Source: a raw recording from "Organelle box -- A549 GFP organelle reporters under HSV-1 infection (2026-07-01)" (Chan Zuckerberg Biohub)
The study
Live A549 human lung adenocarcinoma cells, each well carrying one GFP-tagged organelle marker, were left uninfected or given mCherry-tagged herpes simplex virus 1 (HSV-1) at MOI 3 and imaged on a spinning-disk confocal every 3 h.

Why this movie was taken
It is one of 9 uninfected control fields (well A4) for the ACTB marker, to compare with 16 infected fields (well B4); it was not chosen for any event. Top left: GFP-tagged ACTB (actin cytoskeleton), a maximum projection that may not span the cells' whole depth. Top right: label-free phase, one plane. Bottom left: the virus's mCherry channel, one plane; no virus was added here. Bottom right: Hoechst (DNA), one plane. Seven frames, at 0, 3, 6, 9, 12, 15 and 18 h after virus was added to the infected wells; 0.351 µm per pixel. Fluorescence is reduced in size and shown at fixed contrast with gamma 0.7, so the brightest parts can saturate. Bleaching, drift and focus are uncorrected. Cells can move, divide or detach unseen between frames, and fields of one well may overlap and are not independent replicates.

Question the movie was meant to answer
Without virus, what do the actin reporter, cell shape, cell number and nuclei do over 18 h, as a baseline for the infected wells?

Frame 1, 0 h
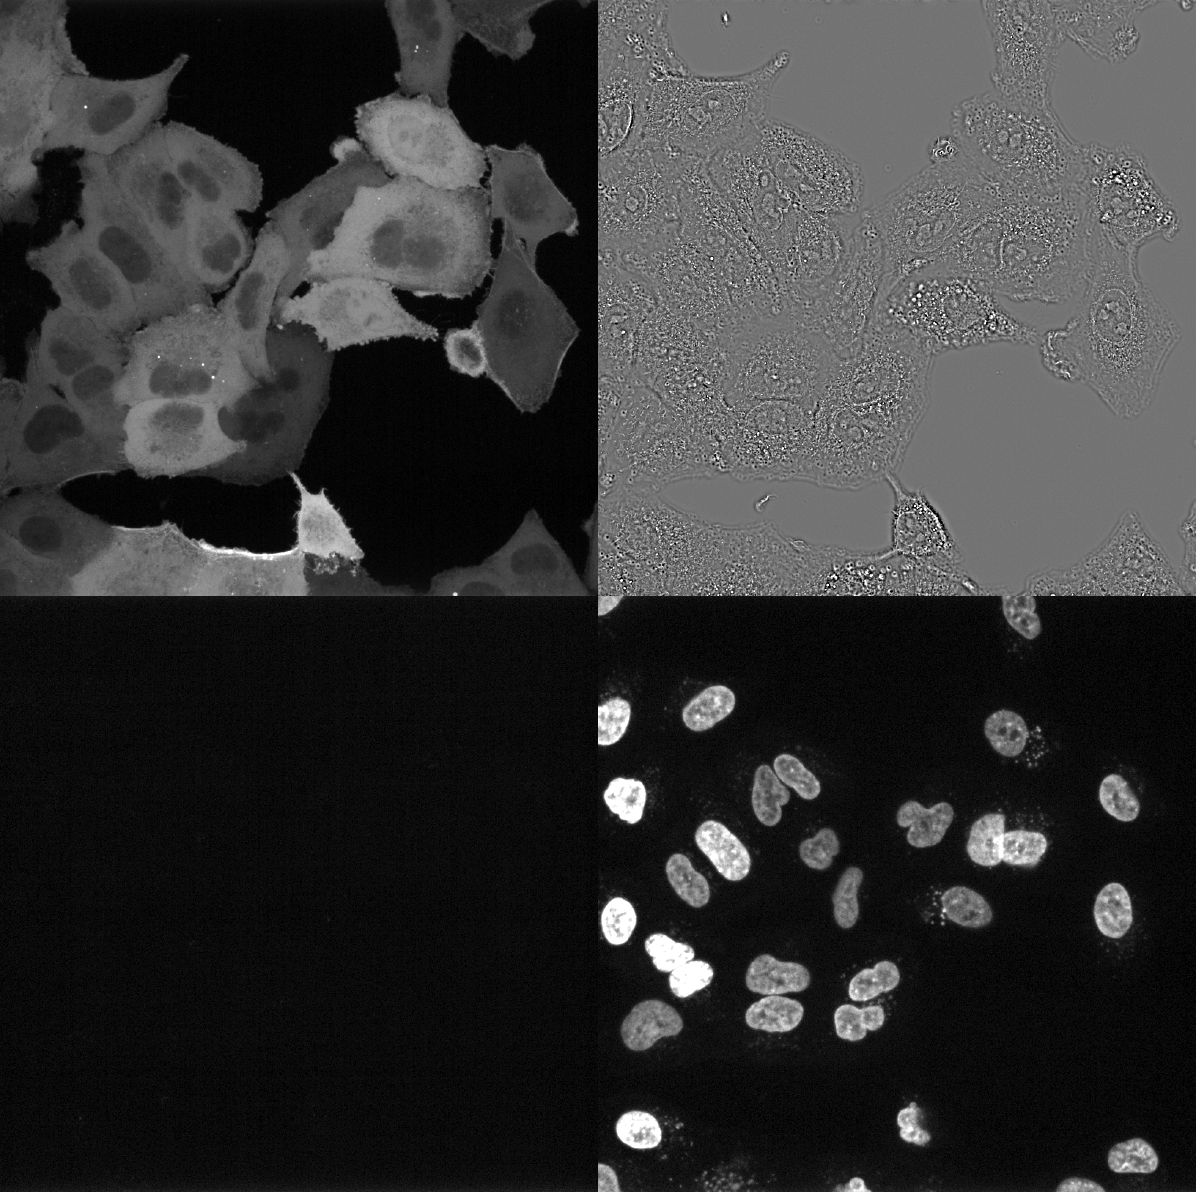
These A549 cells grow as a loose epithelial sheet whose shape depends on actin. Monomers polymerise to push out cell edges, while myosin pulls on filament bundles anchored at adhesions and junctions. GFP-ACTB reports both filaments and unpolymerised actin, so the diffuse cytoplasmic signal, lower over most nuclei, is probably largely soluble monomer and unresolved cortex. Its cell-to-cell differences probably reflect reporter expression and cell thickness more than filament content.

HSV-1 commonly makes cells round up and remodels their nuclei, so this well measures how much of that happens without virus. The mCherry channel is dark, as expected.

At 0 h most cells are spread and attached, covering about 60% of the field and leaving open substrate to move into. Short spikes fringe several free margins, and a bright concave edge beside the lower gap suggests a bundle under tension. One narrow, bright cell there trails a thin process, so compact shapes already exist in the baseline. An actin-rimmed round body about 16 µm across is joined to the margin of a right-hand cell; it shows no Hoechst in this plane and looks like folded membrane in phase, so it is probably a curled ruffle or large bleb rather than a rounded cell.

About thirty nuclei are visible, all apparently in interphase, with no clear mitotic figure. Several are lobed and some are closely paired, so irregular nuclei alone cannot indicate infection. Hoechst brightness varies, through DNA content, dye uptake or focus; the perinuclear specks are possibly dye in lysosomes.

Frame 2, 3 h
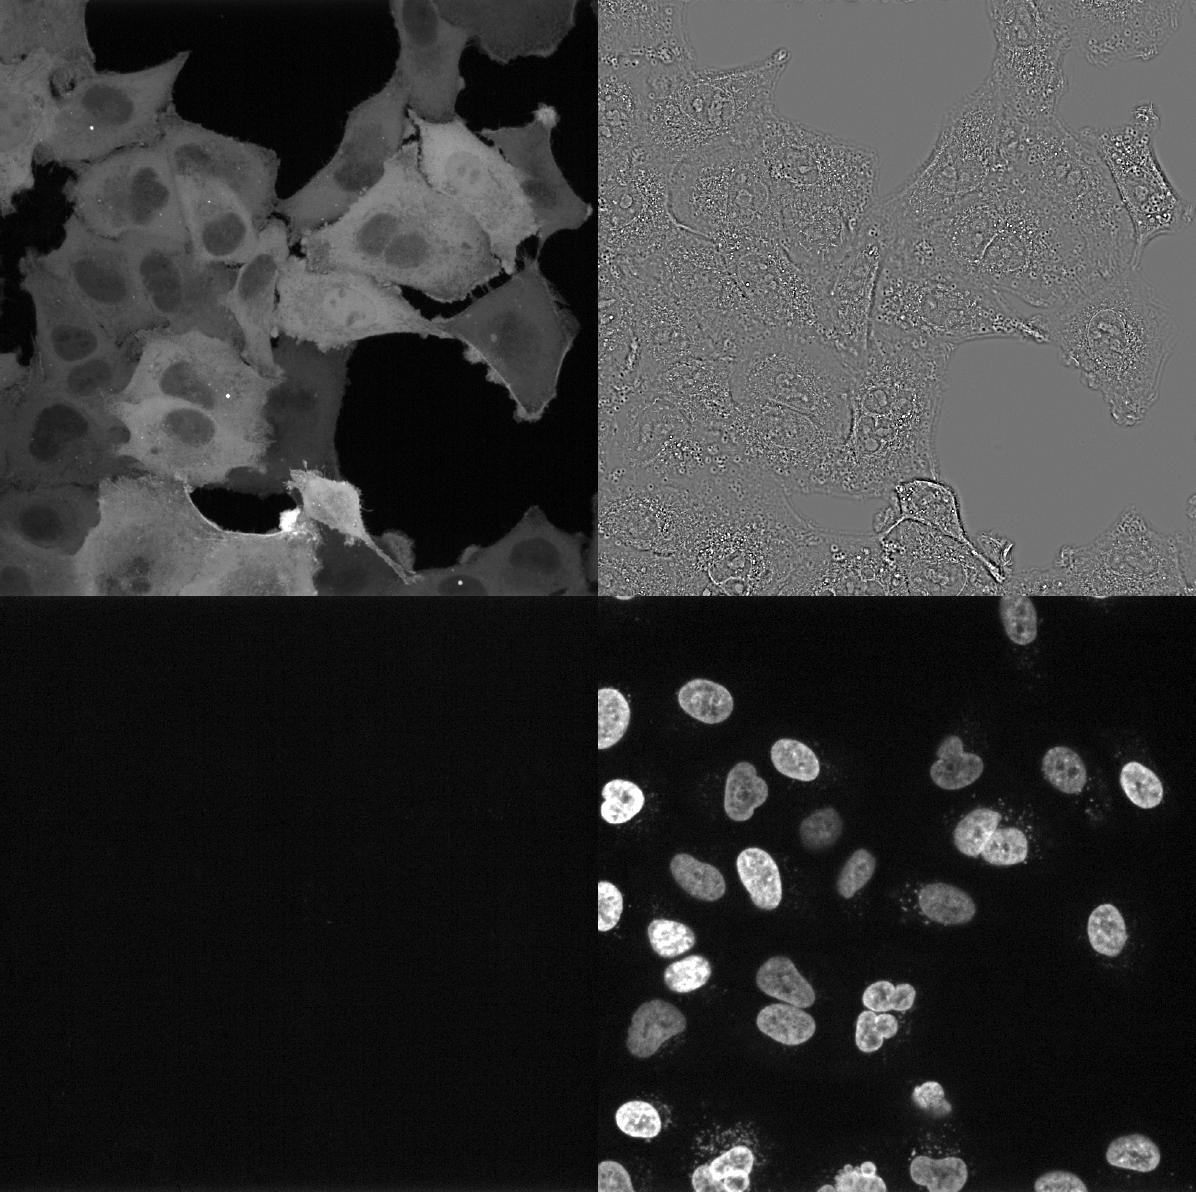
Without virus, the sheet is remodelling and closing space, through crawling and changes in cell contact rather than any visible division. Cells now cover about 70% of the field. The lower gap has narrowed to a small opening as cells below it spread upward; its concave rim is still enriched in GFP-ACTB, consistent with a contractile bundle, though protrusion could do most of the closing. In the right-hand group, the bright upper cell has shifted outward while a neighbour extends into the space it left, and another cell's process now meets the cell beside it.

The narrow bright cell now trails a long process on the opposite side, so it has probably repolarised. The actin-rimmed round body on the right-hand cell has gone, and small ruffles fringe the same margin, as expected if a curled protrusion unfolded or was withdrawn.

Nuclei remain interphase, with no mitotic figure. One three-lobed nucleus becomes less indented while others stay deeply lobed, so nuclear shape changes within 3 h without infection, probably as cells stretch and nuclei rotate. Several extra nuclei at the lower edge most likely entered with moving cells. One of them already carries small round bodies along its border, so nuclear budding or micronuclei are present from early in this baseline.

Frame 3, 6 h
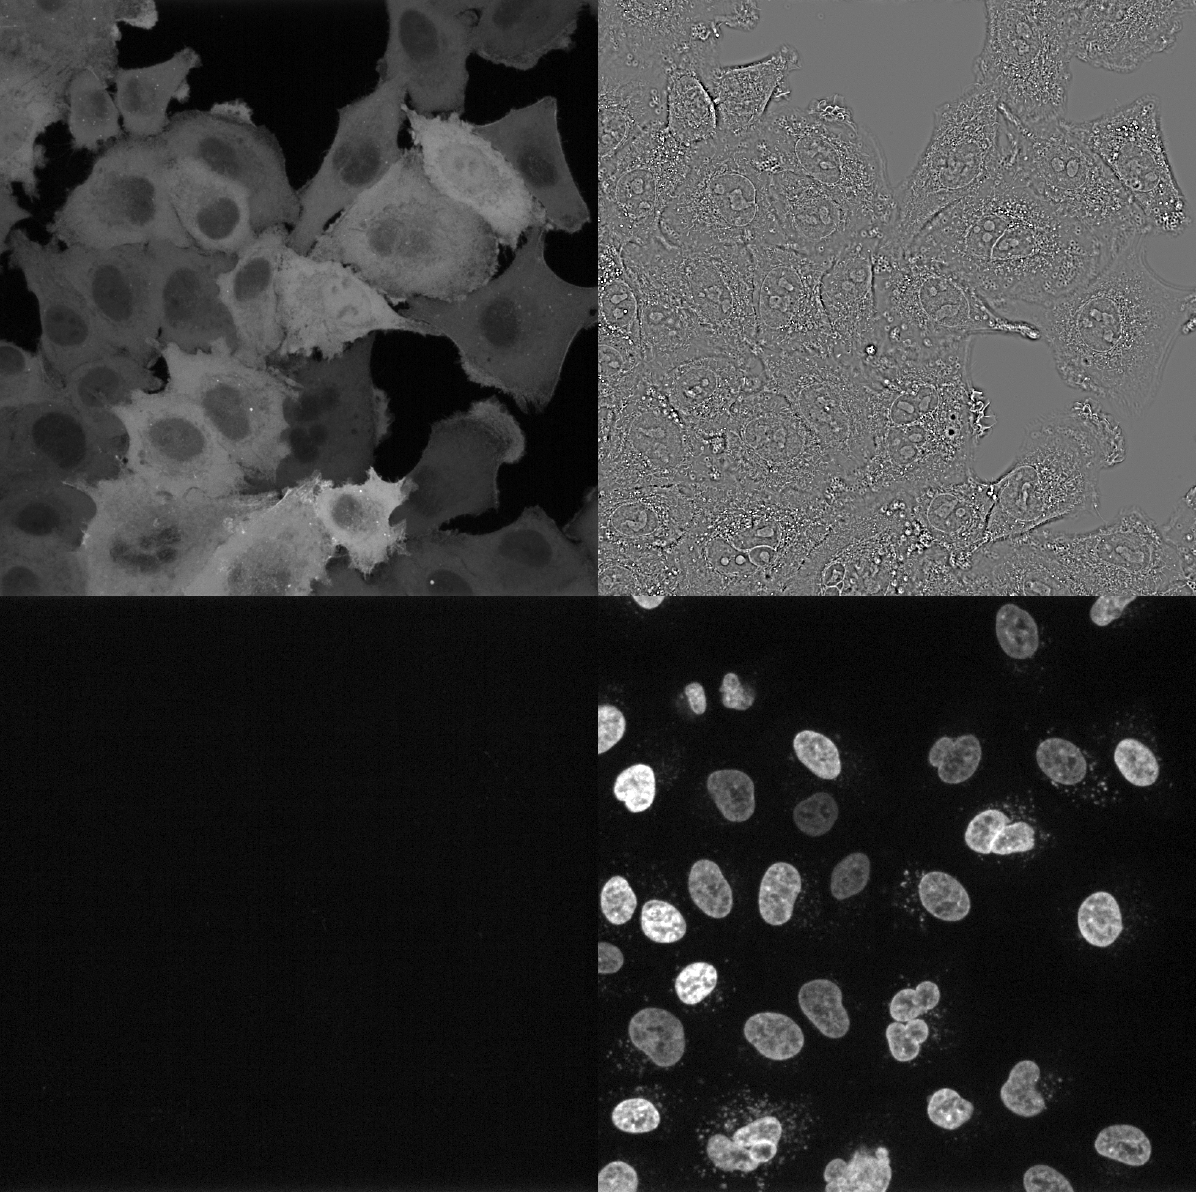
An uninfected cell has probably divided here, the first sign of proliferation in this baseline. The pointed cell at the upper-left margin, which had one large oval nucleus at 3 h, is replaced by two small, closely apposed cells, each with a smaller nucleus. Mitosis itself fell between frames, but daughters in early G1 fit best.

Elsewhere the sheet keeps spreading. The small lower gap has closed, and the narrow bright cell beside it has lost its long process and flattened into a spiky, spread cell, so its compact shape was reversible. A low-GFP cell apparently from below it has crawled into the larger gap, led by a ruffled rim enriched in GFP-ACTB, consistent with branched actin assembly at a leading edge. The right-hand cell has also spread a broad, thin lamella.

Two nuclear pairs on the left have moved apart, so they probably belong to neighbouring cells; another pair stays pressed together within one cell outline, probably binucleate. The mCherry channel remains dark.

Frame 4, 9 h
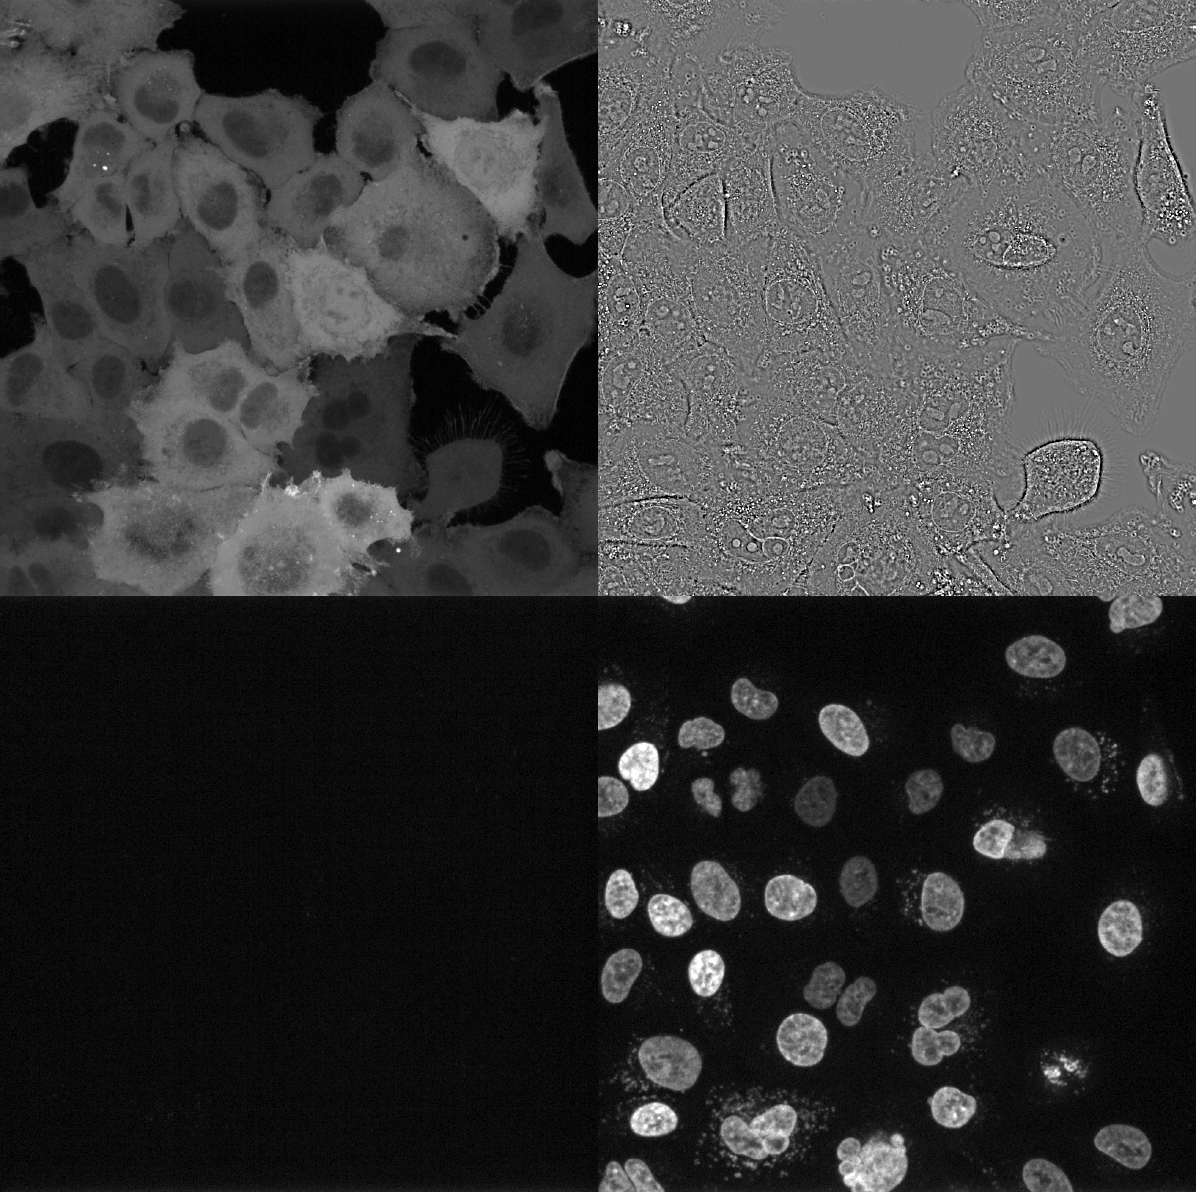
Proliferation now shapes this uninfected sheet: three more cells have probably divided. Two of them lie in the left half of the sheet, one with high GFP-ACTB, and the third is the spindle-shaped cell near the upper gap. Where each had one nucleus at 6 h, two smaller nuclei now sit side by side, mostly in separate cell outlines, although mitosis itself was missed. The earlier daughter pair has separated and spread, and its nuclei have enlarged from about 80-120 to 155-175 µm², which supports the division inferred at 6 h.

The low-GFP cell that had crawled into the larger gap has lost its ruffled rim and pulled in to a compact, refractile body ringed by fine straight processes. These are probably retraction fibres, adhesive tethers left as the cortex contracts. Its indented nucleus is replaced by bright Hoechst clumps, and phase shows no nuclear outline. This could be mitotic rounding with condensed chromatin, early death, or dye-filled lysosomes beneath a nucleus lifted out of plane; the fibres alone do not decide, because interphase cells losing adhesion leave them too (PMC10165398). Virus-free cells can therefore also round up sharply within 3 h.

The central, probably binucleate cell also changes. Phase now draws a sharp refractile contour around its two nuclei, and one nucleus has dropped out of the Hoechst plane while the broad GFP-ACTB outline stays spread. Its middle has probably thickened, although a second cell lying on it is possible.

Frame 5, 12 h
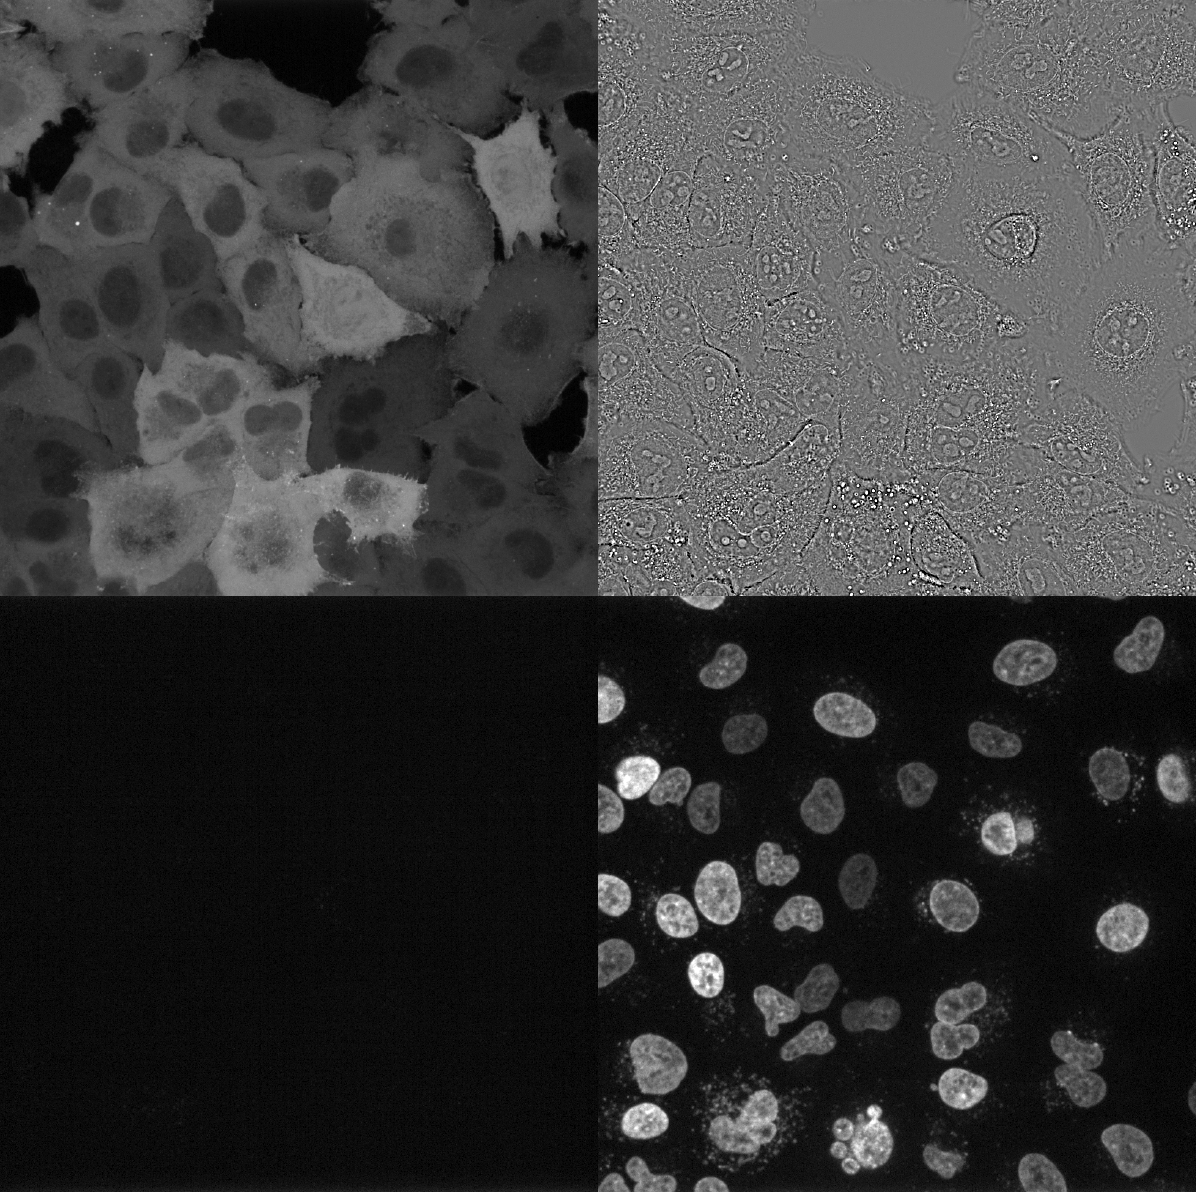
The rounded cell in the larger gap has almost certainly completed mitosis. In its place two indented nuclei lie side by side, about 12 µm apart centre to centre, within a flattened, low-GFP area that fills much of the gap. This favours mitotic rounding over early death at 9 h: the cell pulled in its edges, kept adhesive tethers, then respread.

Two more cells have probably divided unseen. One left-central nucleus is replaced by two in separate low-GFP outlines, and the high-GFP cluster has gained a nucleus where one round nucleus became two irregular ones. The left-hand 9 h daughter nuclei are now larger and smoother, consistent with nuclear expansion in G1.

The right-hand cell has spread into a broad disc, narrowing the remaining space, while the bright upper-right cell has contracted into a narrower, spiky form with concave sides. Near the lower edge, the budded nucleus that has been moving into view since 3 h is now fully visible, ringed by about four round bodies, one apparently still joined to it by a neck. They are possibly micronuclei. Its cell remains spread, which argues against late apoptosis, so nuclear budding and fragmentation also belong in the uninfected baseline.

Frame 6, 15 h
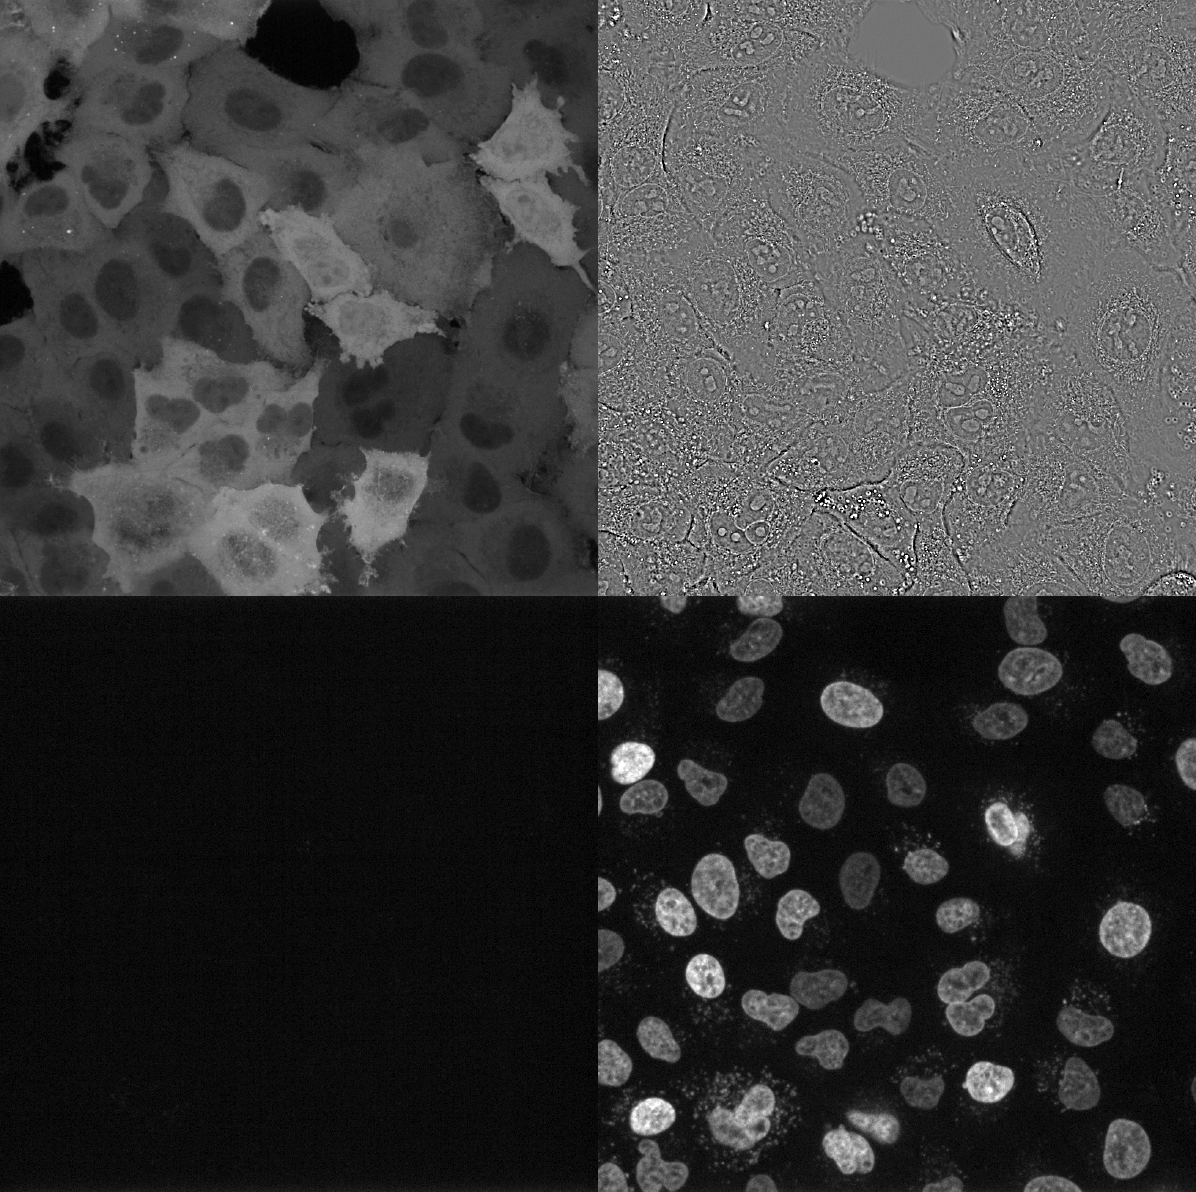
Division is now the main source of change in this uninfected sheet. The bright, contracted upper-right cell and the bright triangular central cell have each been replaced by two compact, spiky GFP-ACTB-rich cells with smaller nuclei. This fits recent daughters still respreading, and the upper-right contraction at 12 h may have been pre-mitotic. A large low-GFP nucleus at lower left, about 357 µm², has probably also become two of about 165-175 µm².

The cell with the fragmented nucleus at the lower edge has probably divided too. Two irregular nuclei sit in spread, GFP-rich cytoplasm, phase shows a cell border running between them, and the round bodies are no longer distinct. The bodies may have been micronuclei or incompletely joined nuclear lobes, and may have rejoined the chromosomes during mitosis.

The two nuclei from the cell that rounded at 9 h have moved apart, from about 12 to 21 µm, and carry their perinuclear granules on different sides. This fits two daughters crawling away from each other, although the border between these low-GFP cells is not resolved. The pair of lobed nuclei beside them, pressed together in one outline since 0 h, is a different, probably binucleate cell.

Spreading has closed the gap below the right-hand disc cell and narrowed the upper gap to a smooth, rounded opening, so room to migrate is shrinking. mCherry remains dark.

